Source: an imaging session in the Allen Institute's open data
# Inhibitory cells of visual cortex follow the picture and the legs, even after the mouse stops working

Halfway through this session the mouse gave up. For 23 minutes it reported 81% of the changes in a stream of flashing pictures. In the last half hour it reported 1%, although the pictures kept coming and it went on running in bouts. That accident tests one of the most striking signals in its visual cortex: a climb in the activity of superficial inhibitory cells when an expected flash fails to appear. The climb looks like anticipation. Yet as long as the mouse ran steadily, it was just as large after the mouse had quit.

What did govern these cells was running and, less expectedly, which picture was being repeated. Each picture held them at its own standing level, nearly twice as far above baseline for some pictures as for others, and the difference lasted through more than a second of blank screen. Together, the results suggest cells that are active by default, lifted by locomotion, and pushed down by pictures, some much harder than others.

## The circuit and the experiment

Cortical inhibitory neurons come in several families. From other work, parvalbumin (PV) cells inhibit the bodies of excitatory neurons, and somatostatin (SST) cells inhibit their dendrites. VIP cells mainly inhibit SST cells and are inhibited by them in return. Layer 1 holds further types, including neurogliaform cells, which produce slow, diffuse inhibition.

In this five-month-old male mouse, inhibitory neurons of all families made the calcium indicator jGCaMP8s. Eight planes in primary visual cortex, from 36 to 318 µm deep, were imaged together about 11 times a second. They yielded 372 cell bodies with clear signals. The families could be watched side by side but could not be told apart, so every family name attached to these cells below is a guess. Activity is given as ΔF/F, the percentage by which fluorescence exceeds a cell's baseline. Differences in it are given in points.

One of eight natural pictures, the set used for training in this protocol, appeared for 250 ms every 750 ms, with grey in between. The same picture repeated until it changed, and a prompt lick after a change earned water. Now and then a flash was omitted, which stretched the grey gap from 0.5 to 1.25 seconds. Five minutes of blank grey screen came before and after the hour-long task, and ten showings of a 30-second film ended the session. No pupil or eye measurements were available, so the effects of running include the arousal that comes with it.

## Two groups take turns, at different depths

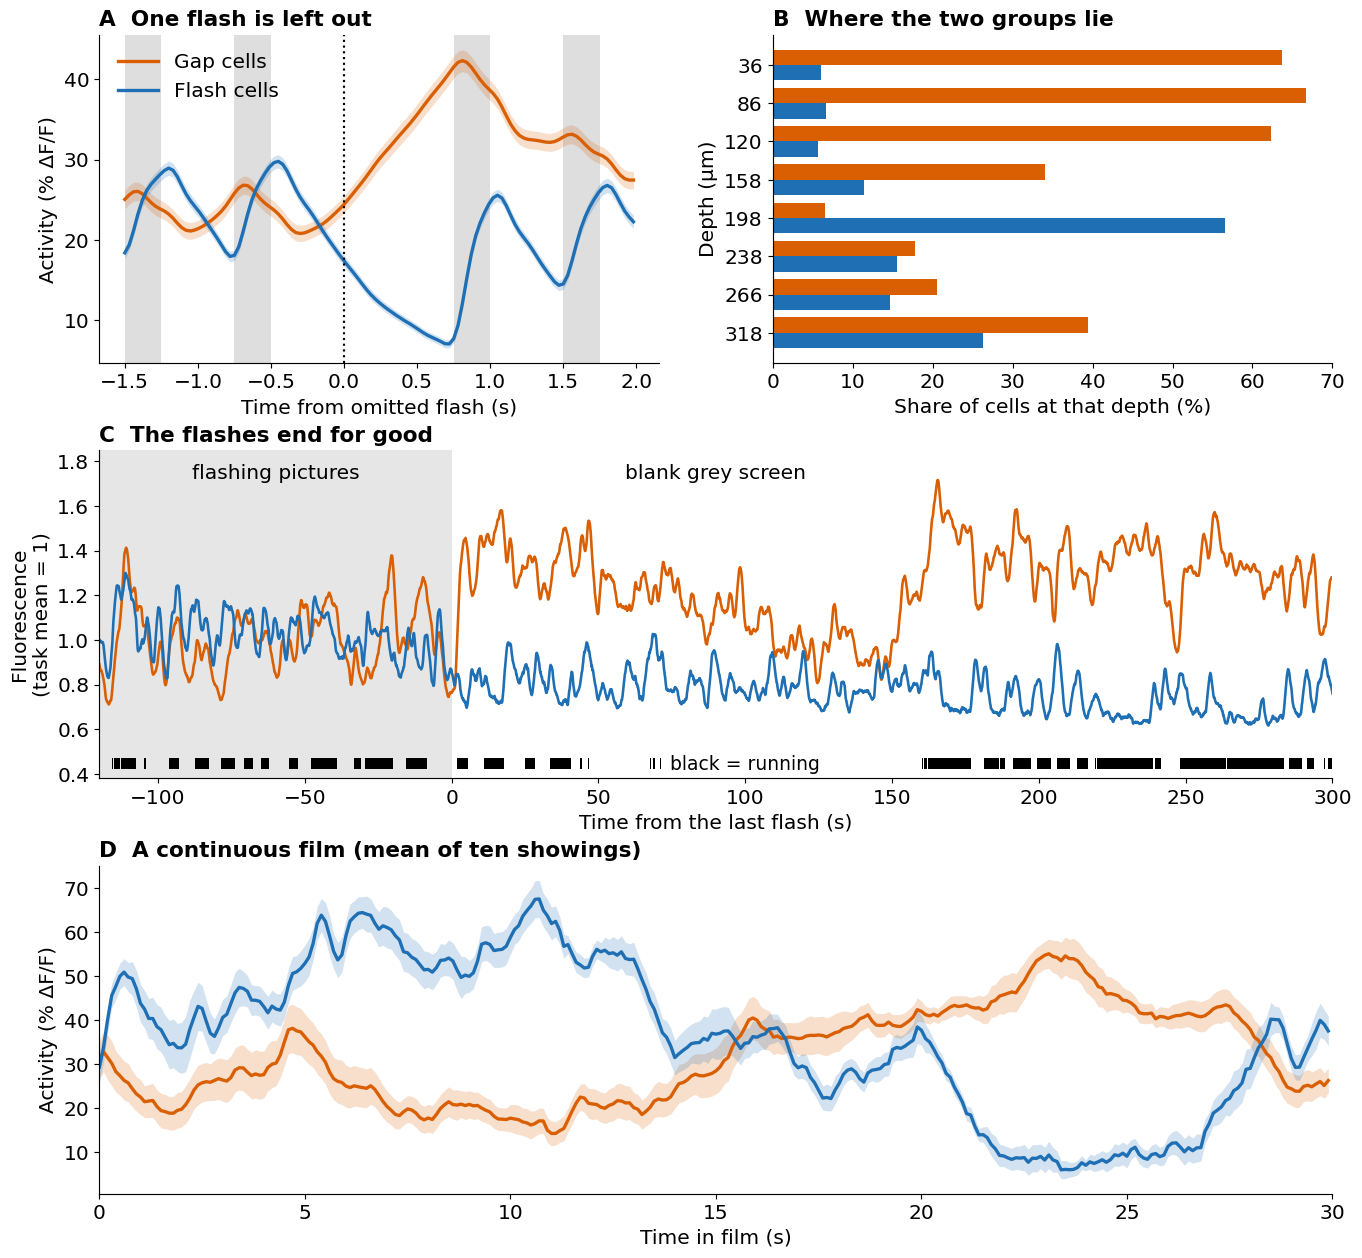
Across 162 omissions, 139 cells (37%) clearly rose, by 15 points on average, and 66 cells (18%) clearly fell, by 14 points (panel A; grey bars mark flashes and coloured bands show standard errors). I will call them gap cells and flash cells. The other 167 changed less. The names mark the two ends of a continuum, but a cell's place on it was very stable: responses to alternate omissions correlated at 0.97 across cells.

Flash cells brightened with each picture, peaked about 0.3 seconds after its onset, and faded until the next one. Their fall in an omission was that fading, continued. Gap cells did the reverse. Each flash turned them down, and about 0.2 seconds after the picture vanished they began to recover. If no flash came, they climbed straight through the moment when it was due, without a jump, until the next real picture cut them off.

Gap cells made up 64% of the cells at 36–120 µm but only 20% at 198–318 µm (panel B). Flash cells went the other way, from 6% to 27%. The gradient was uneven. At 198 µm, 26 of 46 cells were flash cells, and gap cells became more common again in the deepest plane.

VIP cells are known to be suppressed by familiar pictures and to ramp up during omissions in this task (Garrett and colleagues, eLife, 2020). Many gap cells are therefore probably VIP cells, and the flash cells probably include SST and PV cells. But at 36 µm, well inside layer 1, where VIP cells are normally a minority, 21 of the 33 cells were also gap cells. The behaviour probably extends to other families.

## The omission climb heads back to the blank-screen state

A cell that signals a broken prediction should fall quiet once flashes are no longer expected. Gap cells stayed active instead (panel C). With the mouse running in both cases, 130 of the 139 were brighter on the closing blank screen than in the last minutes of the task, by a median of 35%. In the fifth minute of blank screen they were still 27% brighter. They were also 26% brighter on the opening blank screen than early in the task, so neither slow drift nor surprise at the task's end explains the difference. Flash cells were about 30% dimmer on both blank screens.

Across all cells, the response to one missing flash predicted the response to minutes of blank screen, with rank correlations of 0.64 and 0.66 for the two blank periods. An omission seems to give each cell a brief start towards the state it would reach if the pictures never returned.

The opposition also held during the film, which has no flashes to omit (panel D). The two groups traced near mirror images, mostly in one slow swing, correlating at −0.84 across separate showings and at about −0.8 once running was allowed for. Of the 139 gap cells, 122 moved against the flash-cell average.

The probable mechanism is release from visually driven suppression. VIP and SST cells are known to prefer low and high contrast respectively, and their mutual inhibition could produce such a seesaw (Millman and colleagues, eLife, 2020). The seesaw could even tip without a picture. When the mouse stopped running on a blank screen, gap cells dipped on all 32 occasions and flash cells rose on 29. Yet from one showing of the film to the next, the groups tended to fluctuate together (correlation 0.4, or 0.24 with running allowed for). Any inhibition between them, which these recordings cannot demonstrate, must work alongside a shared drive.

## Each picture sets a standing level

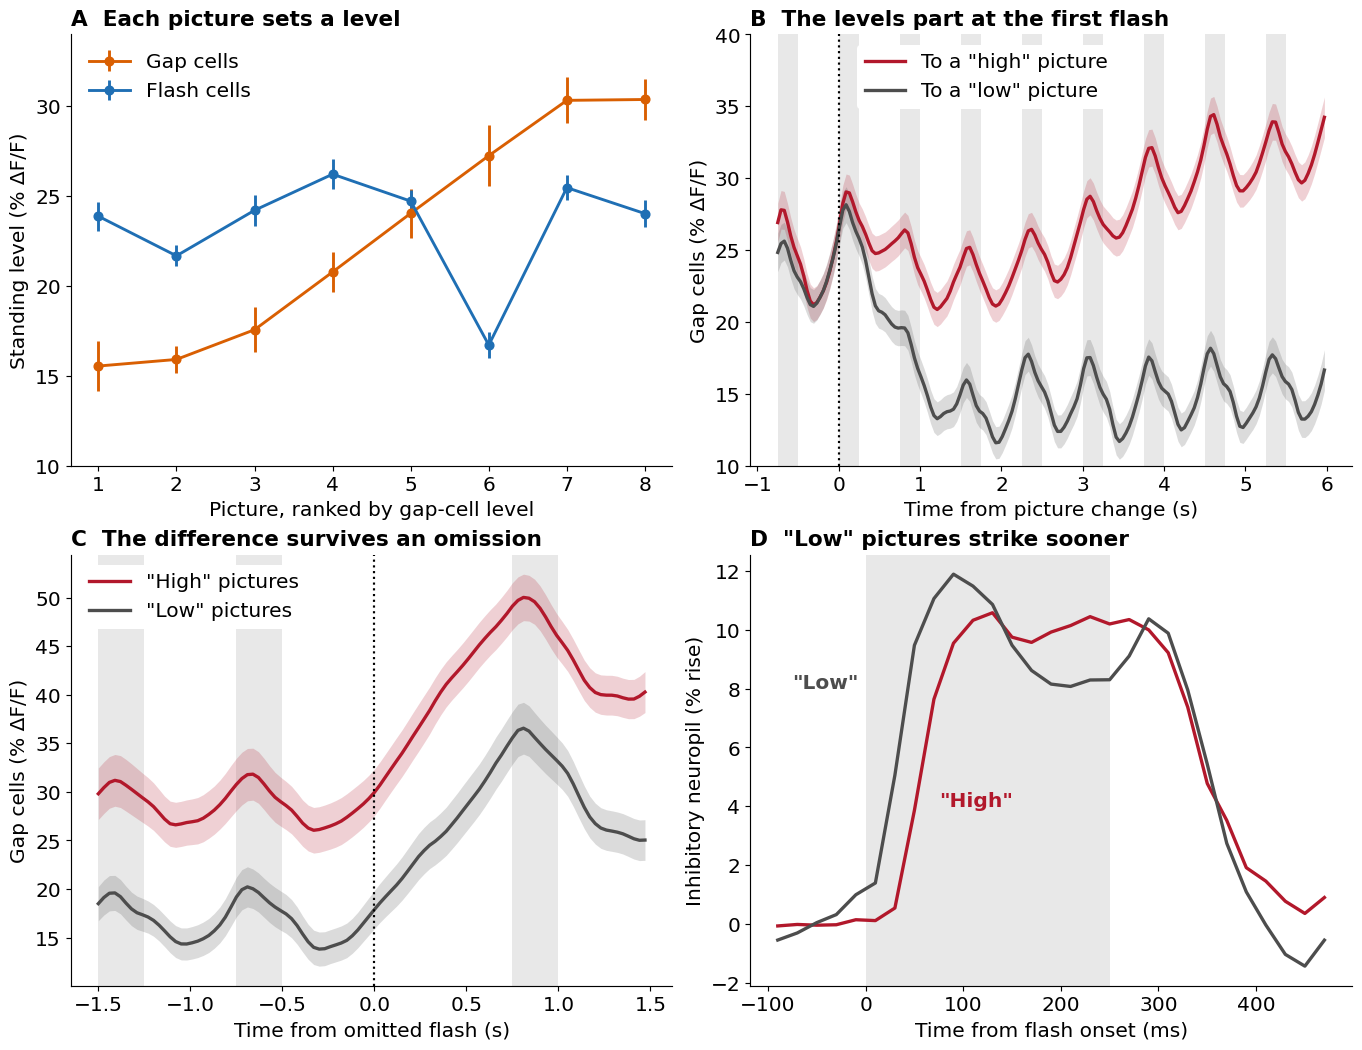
The eight pictures did not suppress the gap cells equally. Averaged over flash and gap, and with running allowed for, the group sat at 15% ΔF/F under one picture and at 30% under another (panel A). The ordering was similar in the two halves of the task (correlation 0.87), and the extremes stayed apart whether the mouse ran or stood still. I will call the top two pictures "high" and the bottom two "low".

The preference was widely shared. The high pair beat the low pair in 96% of gap cells and in 84% of the intermediate cells. Two gap cells typically agreed about the eight pictures with a correlation of 0.50, and still at 0.43 when more than 250 µm apart. Flash cells were selective too, but each in its own way: their typical agreement was 0.04. So flash cells carry varied reports of what a picture contains, while gap cells largely share a single rating of it.

That rating appeared with the first flash of a new picture (panel B, with running and the previous picture allowed for). By the end of the first gap, high and low pictures had already left the gap cells about 6 points apart. The difference reached its plateau of about 14 points after five or six flashes. Much of that slow growth is probably the lag of the calcium signal, because firing estimated from the fluorescence differed as much on the first flash as on later ones.

The difference also outlasted the picture (panel C). Late in an omission, about a second after anything had been on the screen, gap cells stood at 45% after a high picture and 30% after a low one. The climb itself was about the same size for all eight pictures and rode on top of the level.

Lingering calcium surely contributes here too. Midway through an omission, the population's fluorescence identified the preceding picture 73% of the time, against 12.5% by chance, but estimates of fresh firing did so only 24% of the time. Spike recordings in this task found no picture identity during omissions (Nitzan and Buzsáki, Science Advances, 2025). Still, estimated firing in gap cells during omissions was about 40% greater after high pictures than after low ones, or 30% with running allowed for, which suggests a modest real aftereffect.

Blood is another rival, because visual stimulation can dim even fluorescence that does not depend on activity (Yogesh and colleagues, eLife, 2025). The neuropil, the mesh of inhibitory fibres between the cells, did differ by about 10% between high and low pictures. However, the raw brightness of gap cells differed by 17%, and that of flash cells by only 6%. Uniform dimming could supply part of the effect but not the difference between the groups.

## Pictures that strike sooner tend to leave a lower level

What makes a picture "low"? The first tenth of a second offers a clue (panel D). Low pictures drove the inhibitory neuropil to half its peak about 25 ms sooner than high pictures did. Across the eight pictures, the stronger the flash cells' response in the first 100 ms, the lower the gap cells' standing level (correlation −0.86). That window was singled out after the fact, and later parts of the response showed no such relation. It did hold for the same pictures on their first flash after a change (−0.78).

The flash cells' overall activity, however, did not predict the level at all (−0.09). This counts against the simplest circuit, in which gap cells are inhibited in proportion to the summed activity of the flash cells nearby.

My guess is that low pictures have more contrast in the part of the visual field served by this patch of cortex. They would deliver an earlier, sharper volley, which recruits slow inhibition or depresses excitatory synapses, with an effect that lingers into the gap. Gap cells would then report how weak the latest input was, a useful signal for setting cortical gain. This rests on only eight pictures, which were not available to inspect.

## The mouse quits and the climb remains

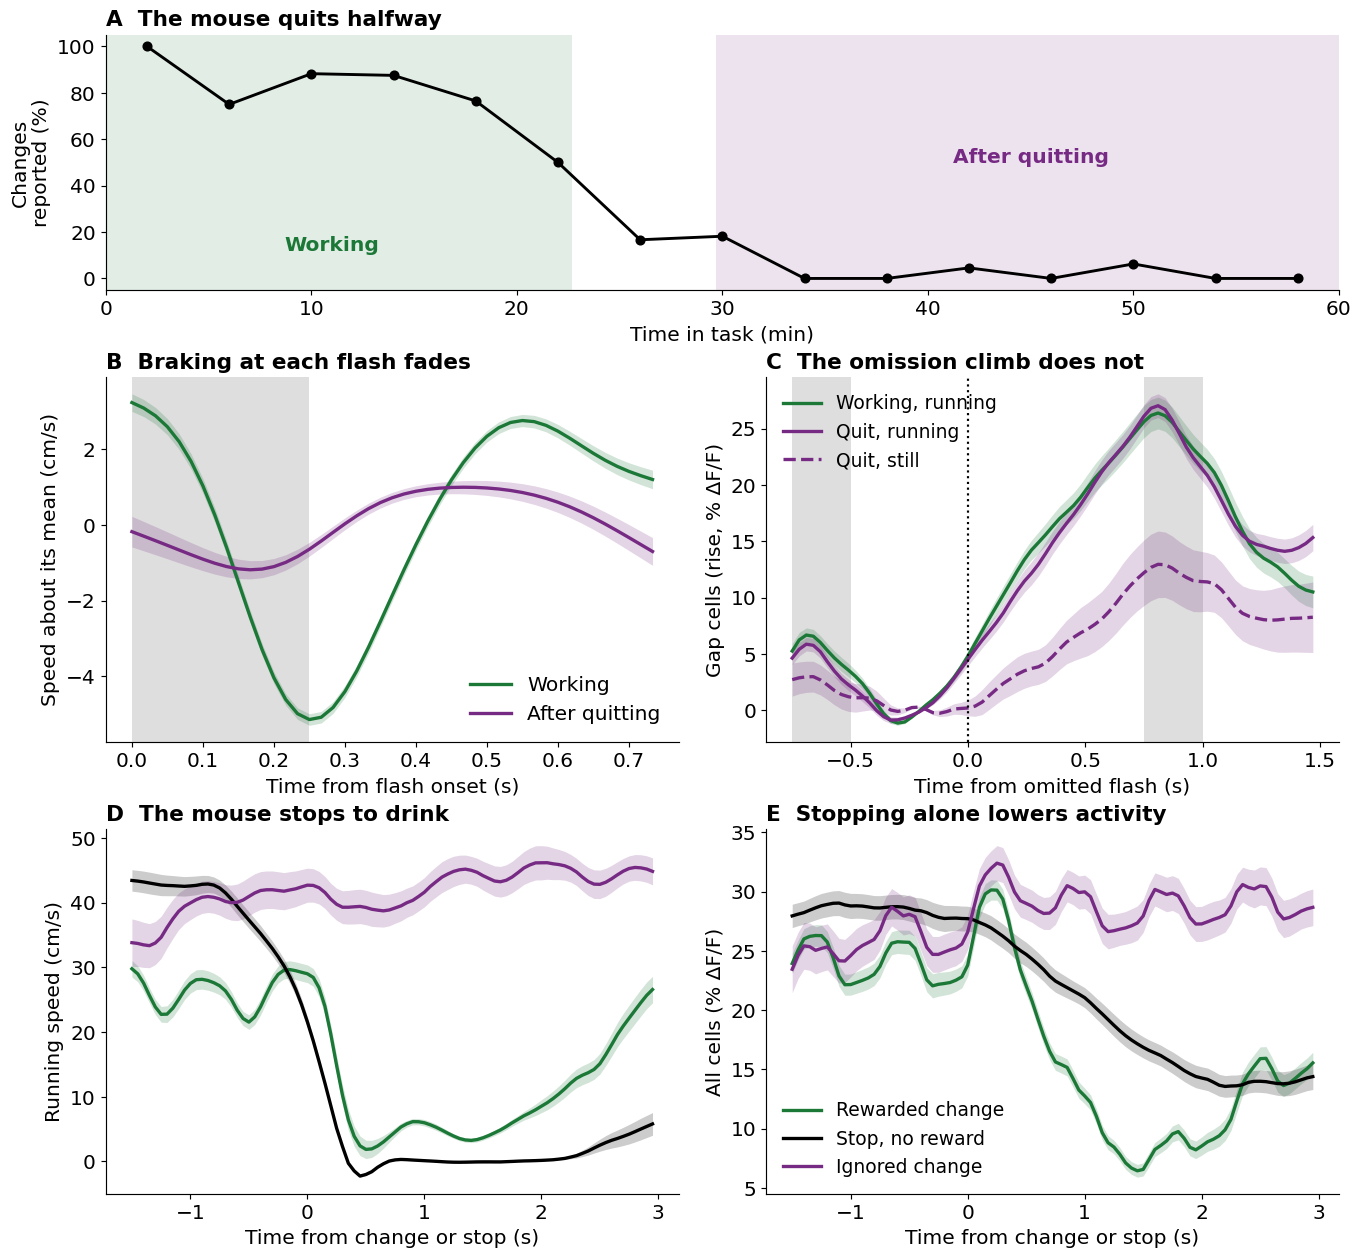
The mouse caught 67 of 83 changes in the first 23 minutes and 2 of 161 in the last 30 (panel A). It had drunk about half a millilitre by the time it faltered, and may have been sated. Its average speed was 23 cm/s in both periods, although later it alternated between faster runs and longer rests.

While it worked, its running followed the rhythm of the screen. It braked at each flash, so that its speed swung by 8.4 cm/s within each cycle even when it did not lick (panel B). It also licked at 43% of the flashes that followed an omission, against 9% of ordinary repeats. After it quit, the swing shrank to 2.2 cm/s and licking after omissions fell to 6%.

The gap cells showed no such loss (panel C). During steady running, their omission response was 20.4 points while the mouse worked (35 omissions) and 20.1 points after it quit (40 omissions). These data allow a change of only about 15% either way, and the match held at similar running speeds. With pauses and rests included, the two figures were 16 and 14 points. Standing still mattered far more: it cut the response to 8.1 points, although only 13 omissions met that condition.

The population also went on registering the changes that the mouse now ignored. After it quit, 98 cells responded reliably more to a changed picture than to the flash before it, and only one responded less. Recovery from adaptation to the repeated picture would be enough to explain this. Not everything was preserved, however. During running, the average response to a repeated flash fell from 3.5 to 2.3 points. Lost attention and an hour of repetition cannot be separated as causes.

The climb therefore needs neither reward nor preparation to lick. It probably arises when visual suppression lifts and uncovers an excitatory drive that running strengthens. An automatic, learned sense of timing remains possible, but these results do not call for one.

## Activity falls after a reward, largely because the mouse stops

Running was the most widespread behavioural influence. It went with higher activity in 77% of cells and lower activity in about 5%.

After a rewarded change, the population gave a brief visual response and then collapsed from 24% to 9% ΔF/F (panel E). In all, 329 cells fell reliably and only 8 rose. This could pass for a reward signal that opens the cortex to learning. But the mouse stopped to drink, halving its speed within about a quarter of a second, well before its typical lick at 0.55 seconds (panel D). Spontaneous stops with no licking or water, which came later in the task, lowered activity by 12 points, against 15 for rewards, and largely in the same cells (correlation 0.64). When the mouse ran straight through an ignored change, activity did not dip. The rewarded fall was faster and somewhat deeper, which leaves room for a smaller effect of drinking or reward.

Running acted differently on the two groups. It brightened gap cells by 28% both during the pictures and on the blank screen, where stillness came mostly from one long rest. It brightened flash cells by 21% during the pictures but gave them no lift on the blank screen. This recalls the known contrast between VIP cells, which follow locomotion even in darkness, and SST cells, which largely need visual input to do so (Pakan and colleagues, eLife, 2016). But a grey screen is not darkness. In front of one, running raises most SST cells and suppresses most superficial PV cells (Dipoppa and colleagues, Neuron, 2018), so the result does not name the flash cells' family. Gap cells may receive a direct movement signal, perhaps through acetylcholine, while flash cells inherit theirs from amplified visual responses.

## A few superficial cells sit out the task

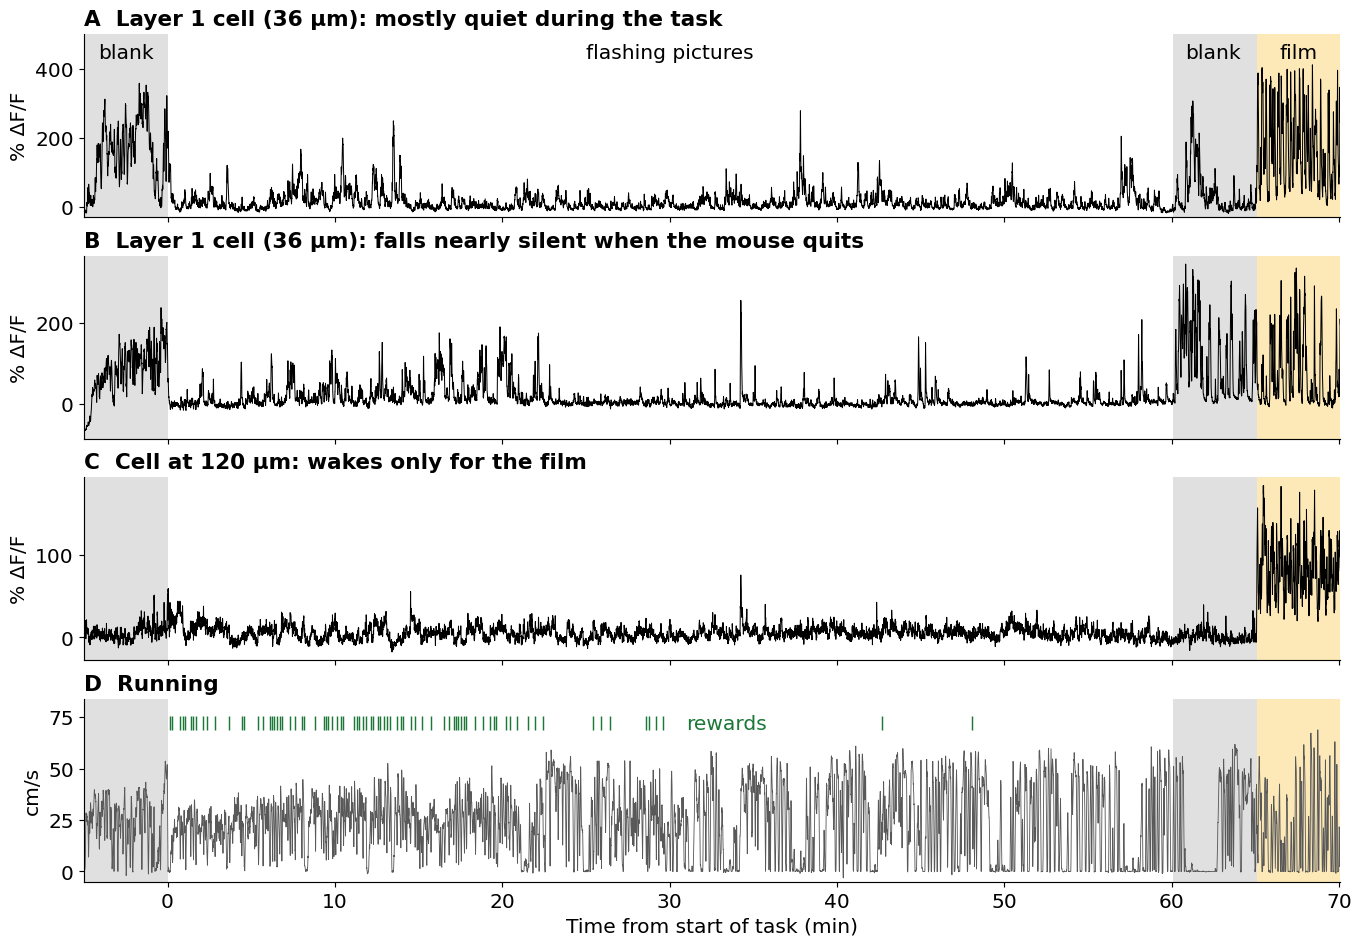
Some cells would look almost silent to anyone who watched only the task. One layer 1 cell averaged 175% ΔF/F on the opening blank screen, 15% during the hour of pictures and 170% during the film (panel A). It was much less active on the closing blank screen, so the display alone did not control it. A cell at 120 µm averaged 6% during the task and 82% during the film (panel C). In all, 22 cells, not all of them quiet in the task, were at least 75% brighter during the film than at the task's end, with the mouse running in both. All but one lay within 200 µm of the surface. About a quarter were as bright on the closing blank screen. The rest may prefer motion, or scenes less worn by repetition.

Another layer 1 cell, a gap cell, went quiet when the mouse gave up (panel B). It was strongly active for 20% of running time while the mouse worked and for only 4% after it quit. It had not faded from view, because it became vigorously active as soon as the flashes ended. Such a cell might combine visual suppression with an input that reports motivation, but one cell picked from hundreds cannot establish that. About half the gap cells grew brighter or dimmer by a fifth or more between the two periods, probably in part because the tissue shifted slightly under the microscope.

## What the session suggests

In this one mouse, two influences stood out in the superficial inhibitory network: visual drive, which lowered it by an amount that depended on the picture, and locomotion, which raised it. Its response to a missing flash was largely predictable from its response to a blank screen, and it survived the animal's loss of interest. If the gap cells are mainly VIP cells, they would relieve excitatory dendrites of inhibition just when the animal is moving and the scene is weak. Those in layer 1 could have the opposite effect. Telling these outcomes apart requires the cells' molecular identities and a view of the excitatory neurons they control.

